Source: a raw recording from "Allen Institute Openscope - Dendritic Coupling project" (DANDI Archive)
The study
A dual-beam two-photon mesoscope images two depths of mouse visual cortex at once, to ask whether coupling between apical dendrites and cell bodies of pyramidal neurons depends on how well visual input matches predictions. Mice are habituated to Gabor sequences and natural movies, whose patterns are violated in later sessions.

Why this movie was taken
One of many recordings, not chosen for what it shows; a session with only habitual forward movies. Awake head-fixed male mouse 656228 (Cux2-CreERT2;Camk2a-tTA;Ai93, 95 days), free to run, primary visual cortex. Layer 2/3 pyramidal neurons express GCaMP6f (brighter when calcium rises). Left: nominal 40 µm, aimed at apical dendrites, perhaps with upper somata. Right: nominal 150 µm, aimed at cell bodies. Bright cells can ghost at the same spot in the other panel. Movies: 'Touch of Evil' 0.8-9.8 s; 'flower' 10.8-19.8, 20.8-29.8, 30.8-39.8 and 40.8-49.8 s; blank screen between. Running (2.5 s means): 6 then 2 cm/s in the first 5 s, later 0-5. 160 frames, 0-50.12 s, about 0.31 s each (three 9.5 Hz frames averaged, blurring fast events). Motion-corrected and denoised by the authors; fixed contrast set per panel, gamma 0.7. Scale not recorded; orientation uncertain.

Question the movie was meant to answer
How does calcium activity in each plane vary over time, and does it relate to the movies, the blanks, running or the other plane?

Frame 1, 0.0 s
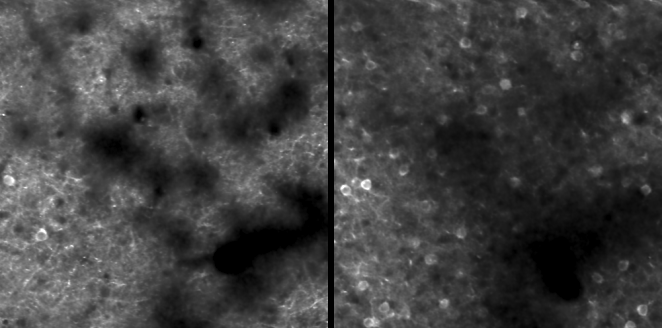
Layer 2/3 pyramidal neurons are being sampled at two levels. Their cell bodies fire the spikes, while their apical dendrites branch toward the brain surface and, as known from other work, receive long-range feedback and local inhibition as well as excitation. Spikes open voltage-gated calcium channels, and dendritic calcium can also enter through NMDA receptors or local regenerative events, so GCaMP6f reports related but not identical signals in the two compartments. The recording can test whether they vary together as familiar movies and blanks alternate and the mouse runs.

The shallow plane holds a dense mesh of fine processes, probably mostly apical tuft branches with some axons, plus two ring-shaped cell bodies near its edge. The deeper plane contains scattered somata, many with dark centres because GCaMP6f is normally kept out of the nucleus; one evenly filled cell may have indicator in its nucleus or be cut off-centre. Blood vessels carry no indicator and appear as dark trunks, and shallow ones probably shade tissue below.

The first movie has not begun, and the mouse is running at about 6 cm/s on average around now. A few somata are much brighter than their neighbours, but one frame cannot separate recent spiking from high expression or resting calcium.

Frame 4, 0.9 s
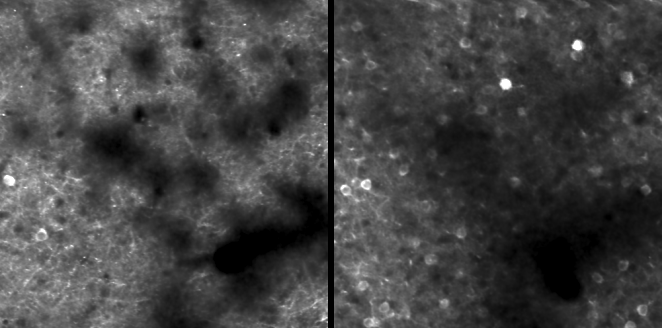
A small set of pyramidal neurons begins firing, probably in bursts, while most neighbours stay at their earlier calcium level. In the deeper plane, GCaMP6f rises in the evenly filled soma and in a second soma touching a steady neighbour. Both are brighter by 0.6 s and intense at 0.9 s, and a third, weaker cell joins near the edge. A short process beside the evenly filled cell also brightens, so that cell is active despite probable nuclear indicator. Meanwhile, a soma beside a small dark vessel dims, consistent with calcium being cleared after earlier activity.

One shallow soma also brightens, but the dendritic mesh shows no matching general rise. Much fainter spots appear in the shallow plane at the two brightest cells' positions. They are probably ghosts of the deep cells or processes directly above them, and being so much weaker they cannot be the source of the deep signal.

The movie starts at about 0.8 s, so the sharpest rise fits a visual onset response. Because each frame averages about 0.3 s, the earlier rise could precede the movie, and running or spontaneous firing remain possible.

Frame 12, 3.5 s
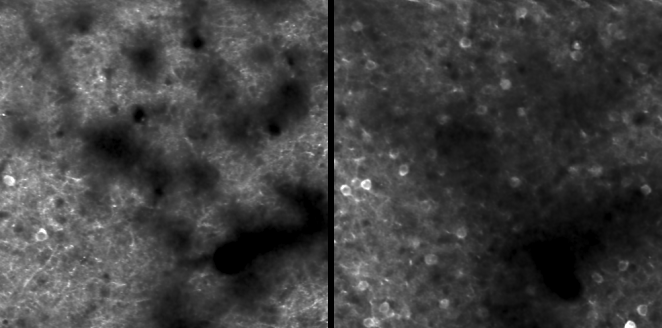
The onset burst ends and activity passes to other cells, so this familiar movie is accompanied by brief, staggered firing in a sparse set of neurons. The evenly filled soma stays intense through 1.3 s but falls steeply by 1.9 s. Its neighbour soma, the one touching the steady cell, fades only gradually after 1.9 s, leaving a small bright spot. Pumps and exchangers clear calcium after firing stops, so the slower decline probably means that spiking continued longer there, though clipped brightness hides when each decay began. The evenly filled cell brightens again from 2.5 s and is almost as bright at 2.8 s as at onset, so it fires a second burst while the film is still running, then fades by 3.5 s.

Meanwhile, other deep somata brighten in turn: one near the edge at 2.2 s, another at 2.5 s, both dim again by 3.2 s, and an edge cell that is intense from 3.2 s. Different preferred movie features could explain this sequence, but one showing cannot separate that from spontaneous or running-related firing.

The shallow mesh stays nearly steady, so these bursts produce no widespread dendritic signal there; the imaged branches may belong to other cells.

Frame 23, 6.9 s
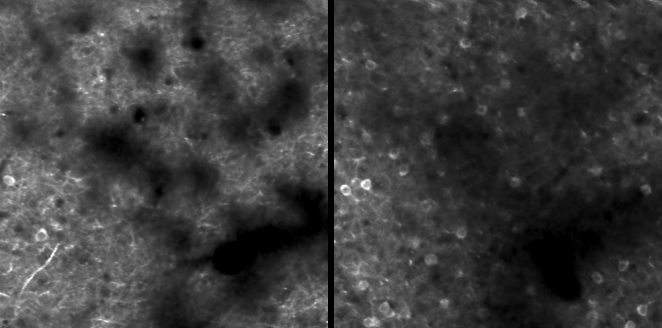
A dendritic tree now produces a strong calcium event, the first clear one in the shallow plane. Several short segments around one long process are at or near their peak by 6.3 s, and the long process, faintly visible since at least 3.5 s, peaks along its whole visible length at 6.6 s. They are probably branches of one neuron passing in and out of the plane. Such a widespread rise fits a burst of back-propagating spikes, a regenerative dendritic event, or both; the segments' slight lead is expected if thin branches fill faster, but does not show where the event began. By 6.9 s the short segments have dimmed more than the long process; thin branches usually clear calcium faster because they have more membrane per volume.

One faint deep soma brightens over the same second, but it lies far across the field from the tree, so it is an uncertain parent. Otherwise deep firing stays sparse: one soma flares at 4.1 s and settles by 4.7 s, while the edge cell and the evenly filled cell dim. The event comes midway through the movie, so neither onset nor blank explains it.

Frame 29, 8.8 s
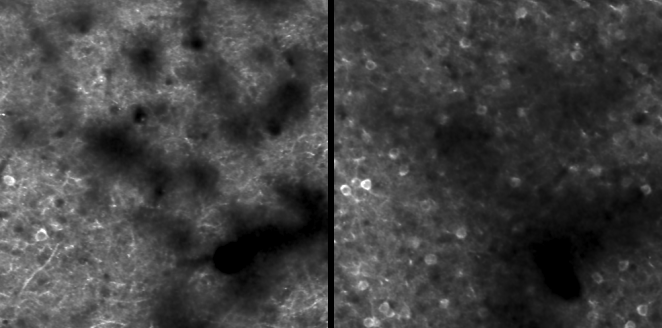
The dendritic tree clears its calcium, so its event was a single transient and not sustained activity. The long process dims along its whole visible length, losing most of its extra signal between 6.9 and 7.6 s, then stays faint to 8.8 s with no second rise. Pumps and exchangers probably removed the calcium once entry stopped, and GCaMP6f's own unbinding also shapes a decay this fast. Fading together along the process fits an event shared by the whole branch rather than one synaptic site, but cannot separate back-propagating spikes from a regenerative dendritic event.

Deep somata stay quiet through most of this interval. The faint deep profile that rose with the tree is near rest by 7.6 s, and at 8.8 s a small deep structure elsewhere begins to brighten, probably another cell's local activity. Both shallow somata remain nearly steady, so their resting brightness probably reflects expression or baseline calcium. The film is still playing, so its presence alone does not keep these cells or dendrites active.

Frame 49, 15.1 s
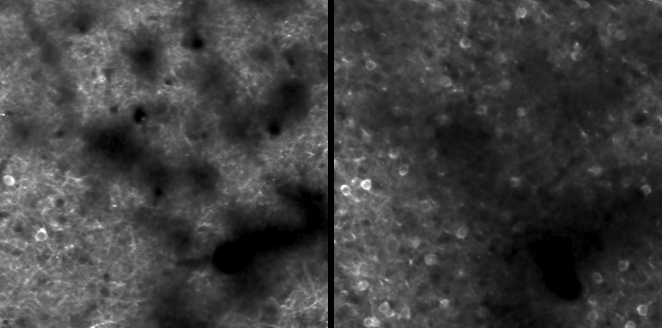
The same dendritic tree fires a second calcium event, so the one at 6.3 s was not isolated. It begins before the film ends, peaks at 9.8-10.1 s and is near rest by 11.0 s. Recruiting the same branches again favours an event that engages the whole cell, such as a burst of back-propagating spikes, over scattered synaptic input. A thin beaded process farther away lights up alongside, but it stayed dark during the first event, so it probably belongs to another cell.

During the blank, the deep soma beside the small dark vessel fires at 10.1-10.4 s while shallow branches close to overhead brighten with it, a possible neuron spanning both planes. The flower movie's start evokes no widespread response, yet one deep cell near the edge, the third and weaker cell of the first film's onset burst, fires again by 11.3 s. That repeat fits a response to film onset.

Mid-film, another deep soma brightens at 13.2 s and more strongly at 14.8 s, probably from short bursts. At 13.9-14.2 s one deep process and a shallow process beyond the large vessel flare far apart, and both are near rest by 15.1 s.

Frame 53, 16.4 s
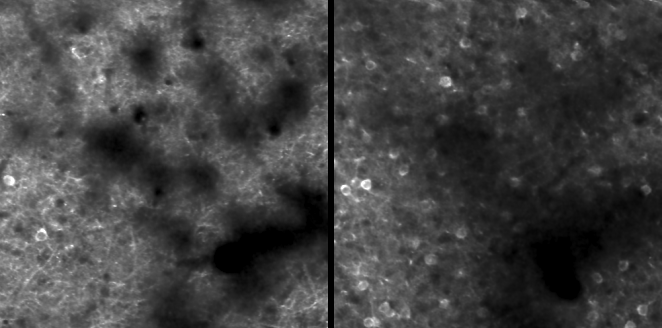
A deep pyramidal neuron fires, and dendrites at both depths probably take part, making a second candidate for a link between the planes. Its soma, which brightened more weakly at 14.8 s, has faded through 16.1 s and is intense at 16.4 s, consistent with a stronger burst of spikes. In that same frame, a thin deep process some distance from the soma lights up, along with a curved process in the shallow plane above nearly the same spot. These could be parts of one apical dendrite slanting toward the surface, filled with calcium by back-propagating spikes. No path connects them, however, so separate cells remain possible. The two processes differ in shape and do not overlap, and the soma lies elsewhere, so a ghost is an unlikely explanation.

Farther away, a small deep spot brightens at 15.8-16.1 s and fades, probably a process with a separate local event.

This burst comes mid-film; firing at the same point in the flower repeats would favour a visual trigger.

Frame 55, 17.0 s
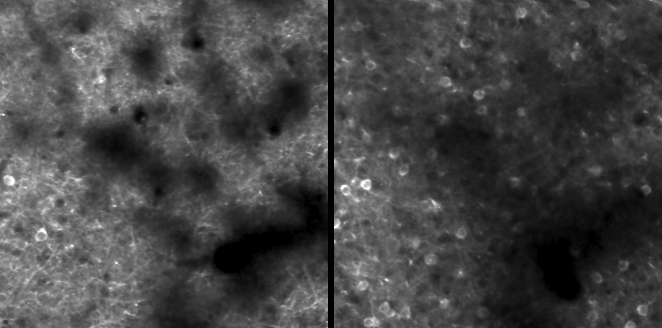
The linked soma and dendrites decay nearly together, which strengthens the case that they belong to one neuron. The deep soma, the thin deep process and the curved shallow process all stay bright through 16.7 s, then drop sharply by 17.0 s, as expected if one short burst filled them all and pumps then cleared the calcium. Averaging 0.3 s per frame hides which compartment led, and a single shared event could still be coincidence, so the link remains probable.

Firing meanwhile passes to other deep cells. A soma at the field's edge flares at 16.7 s and is weaker by 17.0 s, when a second soma, close to the first burster, lights up. Also at 17.0 s, short processes around a faint soma-like profile brighten, perhaps a neuron cut near its surface with its proximal dendrites. The rest of the shallow mesh stays steady. This staggered mid-film order again suggests separate tuning or spontaneous firing over a shared response.

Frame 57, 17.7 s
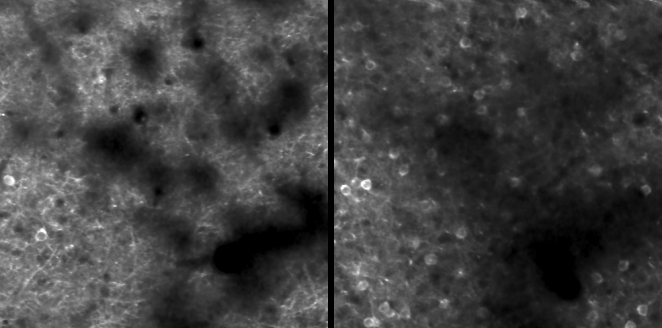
The mid-film run of staggered firing dies down, with each active neuron clearing its calcium on its own schedule. The first burster's soma and the curved shallow process fade further at 17.3 s and are near background by 17.7 s. This shared tail supports one neuron spanning both planes, though the two could still be separate cells active together. The edge soma has also lost most of its flare by 17.3 s.

The second soma stays intense for longer, slightly brighter at 17.3 s and then falling to a faint ring by 17.7 s, so it probably fired a little later. The short processes around the soma-like profile lose their signal steadily over the same two frames, a brief event like the others.

The flower film is still playing and the rest of the shallow mesh stays steady, so continued visual input alone does not sustain these responses.

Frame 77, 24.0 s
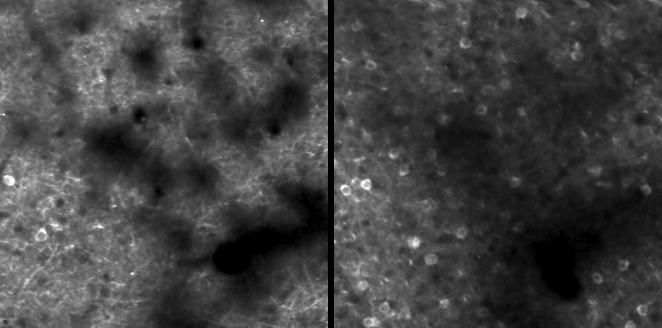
The same shallow dendritic tree fires a third calcium event, so its activation recurs during both films and does not depend on one particular scene. It rises by 18.6 s and peaks at 18.9 s, late in the first flower showing. This time the short segments hold their signal longer than the long process through 19.5 s, so thin-branch clearance does not set every decay; calcium entry probably lasted longer in the segments.

The deep soma beside the small dark vessel fires with it, peaking at 19.2 s. It lies far across the field from the tree, so it is probably not the parent. The shallow branches that joined this soma at 10.1 s brighten with it again, which makes a neuron spanning both planes likely there.

The second flower showing begins at about 20.8 s without a widespread response, but the deep cell near the edge that fired after earlier film onsets fires again by 22.1 s. From 23.3 to 24.0 s another deep soma flares, probably from spikes, as a short shallow process nearby brightens. A shared neuron is possible, but one coincidence is weak evidence.

A tree event near 28.6 s, the matching flower moment, would favour visual drive.

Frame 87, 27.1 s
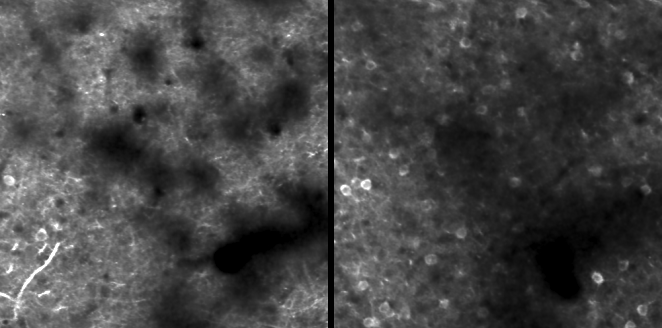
The shallow dendritic tree fires a fourth calcium event, sooner in the flower film than its first-showing event. It is quiet through 26.5 s, rises at 26.8 s, and by 27.1 s its long process, surrounding segments and a side branch joining near the field's edge are intense. That visible junction strengthens the idea of one neuron's arbor filling as a unit. This onset falls about 6 s into the film, against about 7.5-7.8 s in the first showing, when the tree was still quiet at the point matching 27.1 s. Tight locking to one scene therefore looks less likely, though loose visual drive, behavioural state or internally generated bursts remain possible.

The faint deep soma that rose with the tree's first event rises again with this one. It was silent during the second and third events and lies far from the tree, so it may be a frequent partner rather than the parent. A deep soma beside the large vessel also brightens at 27.1 s, again far across the field.

Earlier, the deep soma and short shallow process active at 23.3-24.0 s both faded by 24.6 s, which modestly supports a shared neuron. The film-onset cell fires at 24.6 and 26.8 s too, so it is not selective for onsets.

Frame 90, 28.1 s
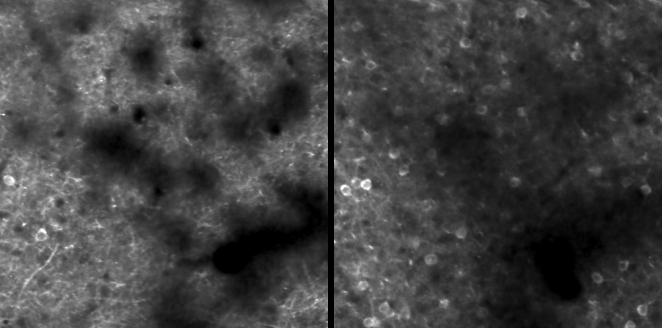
The dendritic tree clears its fourth calcium event, with its thin branches leading. By 27.4 s the short segments have lost about half of their signal while the long process is still intense; it then falls steeply by 27.7 s and is faint at 28.1 s, when the side branch is also near background. This matches the first event, as expected if calcium entry was brief and thin branches have more membrane per volume for pumping it out, but not the third, when the segments outlasted the long process. The course of calcium entry therefore probably varies between events.

The shallow ring-shaped soma beside the tree stays at its usual level, so it shows no sign of being the parent. A small spot near it brightens from 27.7 s and is bright at 28.1 s, after the tree has decayed, so it is probably a local event in another process.

The deep soma beside the large vessel also fades to its resting level by 28.1 s. Similar timing fits coincident brief bursts, but its distance still argues against one neuron. The matching flower moment, near 28.6 s, has yet to come.

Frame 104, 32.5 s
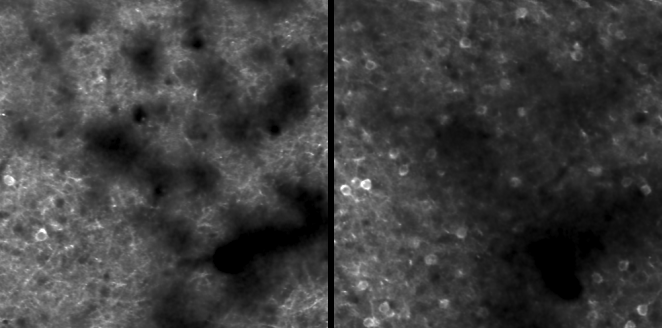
The dendritic tree does not fire again at the flower moment matching its first-showing event. At 28.7 s its long process is still losing signal, and no fresh rise follows, so fixed locking to that scene looks less likely.

In the film's last second, from 29.0 to 29.9 s, two short deep processes flare, one beside the evenly filled soma, which stays steady. A beaded shallow process brightens almost above the other one for the same second, and all three signals are largely gone by 30.3 s. One slanting dendrite could carry the overlying pair, but without a path or a responding soma, the link is weak. During the blank, a single shallow spot brightens at 30.3 s, probably a local event or a process crossing the plane.

The third showing, from about 30.8 s, evokes no widespread response. A deep soma squeezed between the persistently bright pair flares at 31.2 s and fades within two frames, its first clear burst and a possible onset response, while the cell that fired after earlier onsets stays silent. By 32.5 s the tree's long process is almost invisible while a few deep soma outlines emerge faintly; a slight depth shift could contribute. The shallow ring-shaped soma is unchanged.

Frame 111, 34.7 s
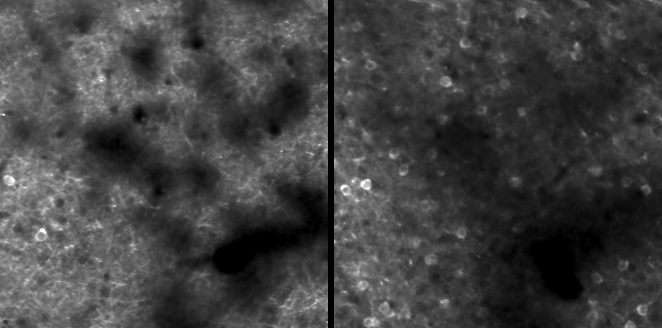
One deep pyramidal neuron fires about 3.6 s into the third flower showing. Its soma is barely visible through 34.0 s, brightens at 34.4 s and is bright at 34.7 s, as expected from a short burst of spikes. It is the same cell that burst at 16.4 s, and in the first showing it also brightened weakly at this film moment, about 4 s in. A repeat at the same moment favours visual drive, although the second showing evoked nothing from it. Nothing brightens at the same spot in the shallow plane, so it is not a ghost from there. No shallow branch rises with it either: its spikes may have raised too little dendritic calcium to see.

The shallow plane shows only brief, local events beforehand. One spot peaks at 32.8 s, another at 34.0 s, and short processes near the field's edge beyond the large vessel flare at 33.7-34.0 s and fade by 34.4 s. These same processes flared at 14.2 s, again close to the same film moment, so they too may follow the film. They lie far from the soma and are probably other cells' dendrites or axons.

The recurring dendritic tree stays silent, and so does the deep soma that flared at 24.0 s, which is a different cell.

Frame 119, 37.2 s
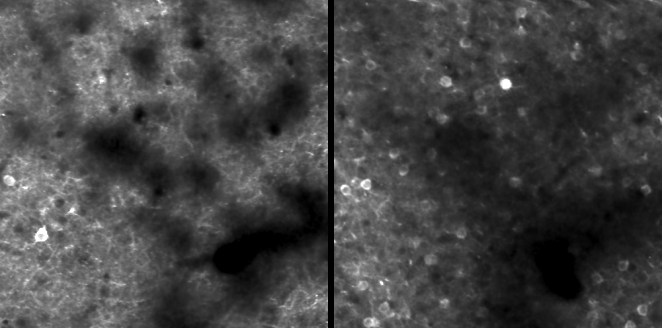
Pyramidal neurons at both depths become active together about 6.4 s into the third flower showing, after one deep cell fires twice. That deep soma fades by 35.6 s and is intense at 36.3-36.9 s, so a second, larger burst probably recharged its calcium. It is the cell that burst at 16.4 s, at nearly the same film moment, and the soma that followed it at 17.0 s follows again at 36.9 s, more weakly. Repeated order and timing in the same cells favour visual drive, though the second showing evoked neither. The curved shallow process linked to the burster at 16.4 s rises only faintly now and the thin deep process stays dark, so that link is looser than it seemed.

The evenly filled soma, a cell that burst in the first film, rises at 36.9 s and is intense at 37.2 s, with a thin process beside it, probably a proximal dendrite.

In the shallow plane, the ring-shaped soma flares at 37.2 s, its first clear burst, and a branched process near it brightens too, perhaps its own dendrite. It lies far from the active deep somata, so separate cells are firing together. The mouse averages about 5 cm/s between 35 and 37.5 s, so running could have raised activity.

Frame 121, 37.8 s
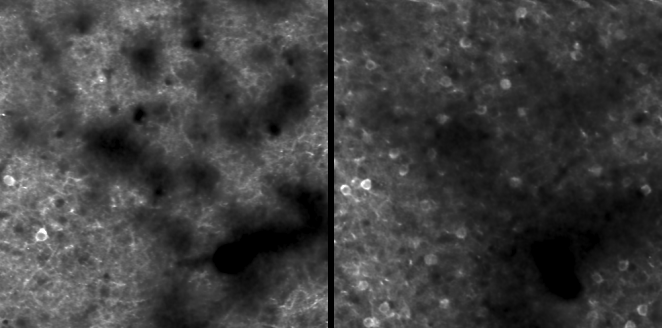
The joint activity ends as neurons at both depths clear their calcium on similar schedules, although the flower film is still playing. The evenly filled soma stays bright at 37.5 s, then falls to a dim disc by 37.8 s, while its thin process is already weaker at 37.5 s. The deep cell that fired twice fades steadily, with no third burst.

The shallow ring-shaped soma and the branched process near it stay bright together through 37.5 s. By 37.8 s the process has sunk into the mesh and the soma is a bright ring again. This shared timing supports the process being its dendrite, probably clearing faster because it is thin.

The evenly filled soma was silent at this film moment in the first and second showings, so its burst was not a fixed response to the scene. The repeat across showings is confined to the cell that fired twice and its follower.

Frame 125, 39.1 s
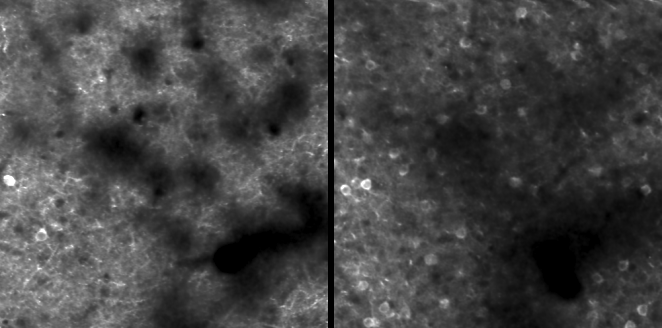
After about a second of near silence, a shallow neuron fires while the flower film is in its last second and a half. The evenly filled soma is close to rest by 38.5 s, and the shallow ring-shaped soma dims slightly. The other shallow soma, at the field's edge, rises a little at 38.8 s and is intense one frame later, as expected from a burst of spikes. The bright deep pair lying almost beneath it does not brighten, so this is not their ghost. A fine branch just beside it brightens in the same frame, probably its own dendrite filled by the spikes, while the rest of the mesh stays steady.

From 38.8 s, a beaded shallow process and a short deep process nearly beneath it light up at the same edge, well away from the firing cell, and peak at 39.1 s. The arrangement resembles the pair at 29.6 s and falls late in the film as that one did, but it lies in a different part of the field. These are therefore different branches, and the similar timing is not a repeat of one response.

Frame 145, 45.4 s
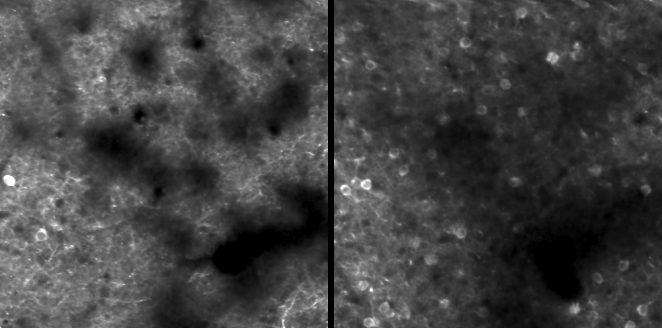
Different deep neurons fire in sequence around the start of the fourth flower showing at about 40.8 s. The soma beside the small dark vessel begins rising in the blank, at 40.3 s, is intense from 40.7 to 41.6 s, and the shallow branches close to overhead rise and fall with it. The same soma and branches were active together near 10.1 and 19.2 s, so one neuron spanning both planes is likely, though no path joins them.

The evenly filled soma rises by 41.3 s, is intense from 41.6 to 43.2 s, and is still falling at 44.4 s. Such a long plateau suggests sustained or repeated spiking, but clipping hides its shape. This cell also joined the first film's onset burst. The edge cell of that burst fires at 41.6-41.9 s, as it did after the first two flower onsets but not the third, so an onset response is plausible but unreliable.

Just before, as the third showing ended at about 39.8 s, a short shallow process and a nearby deep spot lit up together. By 45.4 s two other deep somata have brightened, one beside the large vessel, while a curved shallow process brightens some distance from it. The shallow edge soma has fired repeatedly, brightening again from 42.6 s, dipping near 45 s and intense at 45.4 s.

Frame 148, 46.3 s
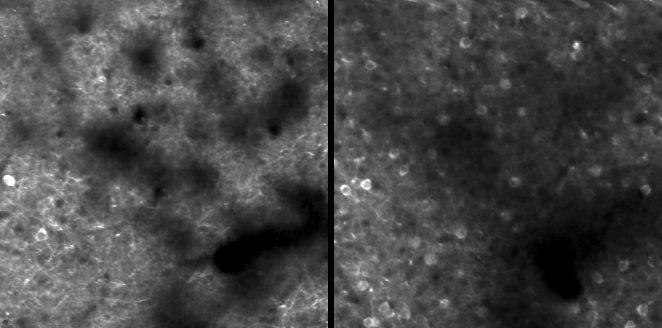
The two deep neurons active at 45.4 s clear their calcium on different schedules, so they are probably separate brief bursts. The soma far from the large vessel drops sharply by 45.7 s and is a faint outline by 46.0 s. The vessel-side soma stays bright through 45.7 s and has lost about two thirds of its extra signal by 46.3 s. The curved shallow process some distance from it follows a similar course, which modestly supports a neuron spanning both planes. That process also brightened weakly at 41.0 s while this soma was silent, so the pairing is not exclusive.

As these decay, a small compact deep body beside a steady ring-shaped soma brightens by 46.0 s and stays up at 46.3 s. It is the bright spot left by the neuron that burst at the first film's onset, so this is probably a smaller burst of that same cell. The deep spot that brightened near this flower moment in the first showing lies elsewhere.

The shallow edge soma remains intense, so it is probably still spiking, though clipping hides its course.

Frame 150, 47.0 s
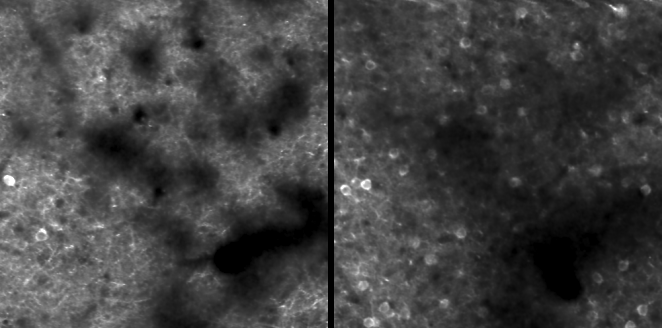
A deep neuron at the field's edge fires about 6.2 s into the fourth flower showing. Its soma rises only faintly through 46.7 s, then becomes bright at 47.0 s together with a thin process beside it, probably a proximal dendrite filled by the same burst of spikes. Nothing brightens at that spot in the shallow plane, so this is not a ghost.

The edge soma that flared near this film moment in the first showing lies at a different edge, so these are two cells and their similar timing is no evidence of visual drive. The deep cell that fired about 5.5 s into the first and third showings stays silent in this one, so any such response is unreliable. The recurring dendritic tree also stays silent near the film moment of its second-showing event, further weakening tight scene locking.

The small compact body beside the ring-shaped soma loses most of its signal by 46.7 s while that soma stays steady, supporting separate structures. The shallow edge soma stays bright but is slowly fading, and the fine branch beside it fades in step, so its activity reaches at least one imaged dendrite.

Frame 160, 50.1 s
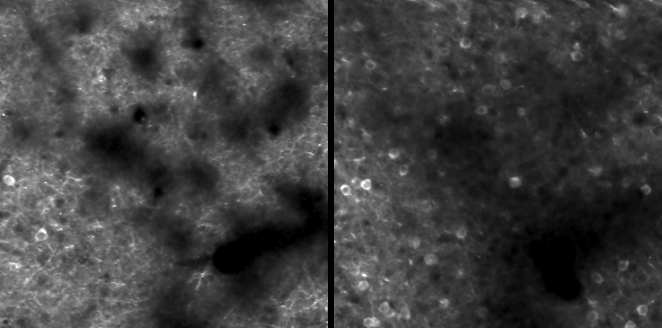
Several small signals rise late in the flower film and as it ends, and one of them repeats an earlier event. At 49.2 s a short deep process flares with a shallow process close to overhead; both are fading by 49.5 s. Pairs also lit up at 29.6 and 39.1 s, but each lies in a different part of the field, so they are different branches and not one repeated response. At 49.8 s, as the film gives way to the blank, a short shallow process and a nearby deep spot light up together, the same two that did so at the end of the third showing. That repeat could be one neuron responding to film offset, but the first two showings lacked it.

The evenly filled deep soma rises modestly at 49.2 s and settles by 50.1 s. The shallow edge soma and the branch beside it have returned to rest by 48.2 s. The deep edge neuron's 47.0 s burst clears by then too, but it fires again from 48.9 s and is still raised at 50.1 s.

Another deep soma is brightest at 49.8 s and already falling at 50.1 s, probably after a short burst, while a shallow spot and branches near the large vessel brighten. The recording stops before these can be followed.

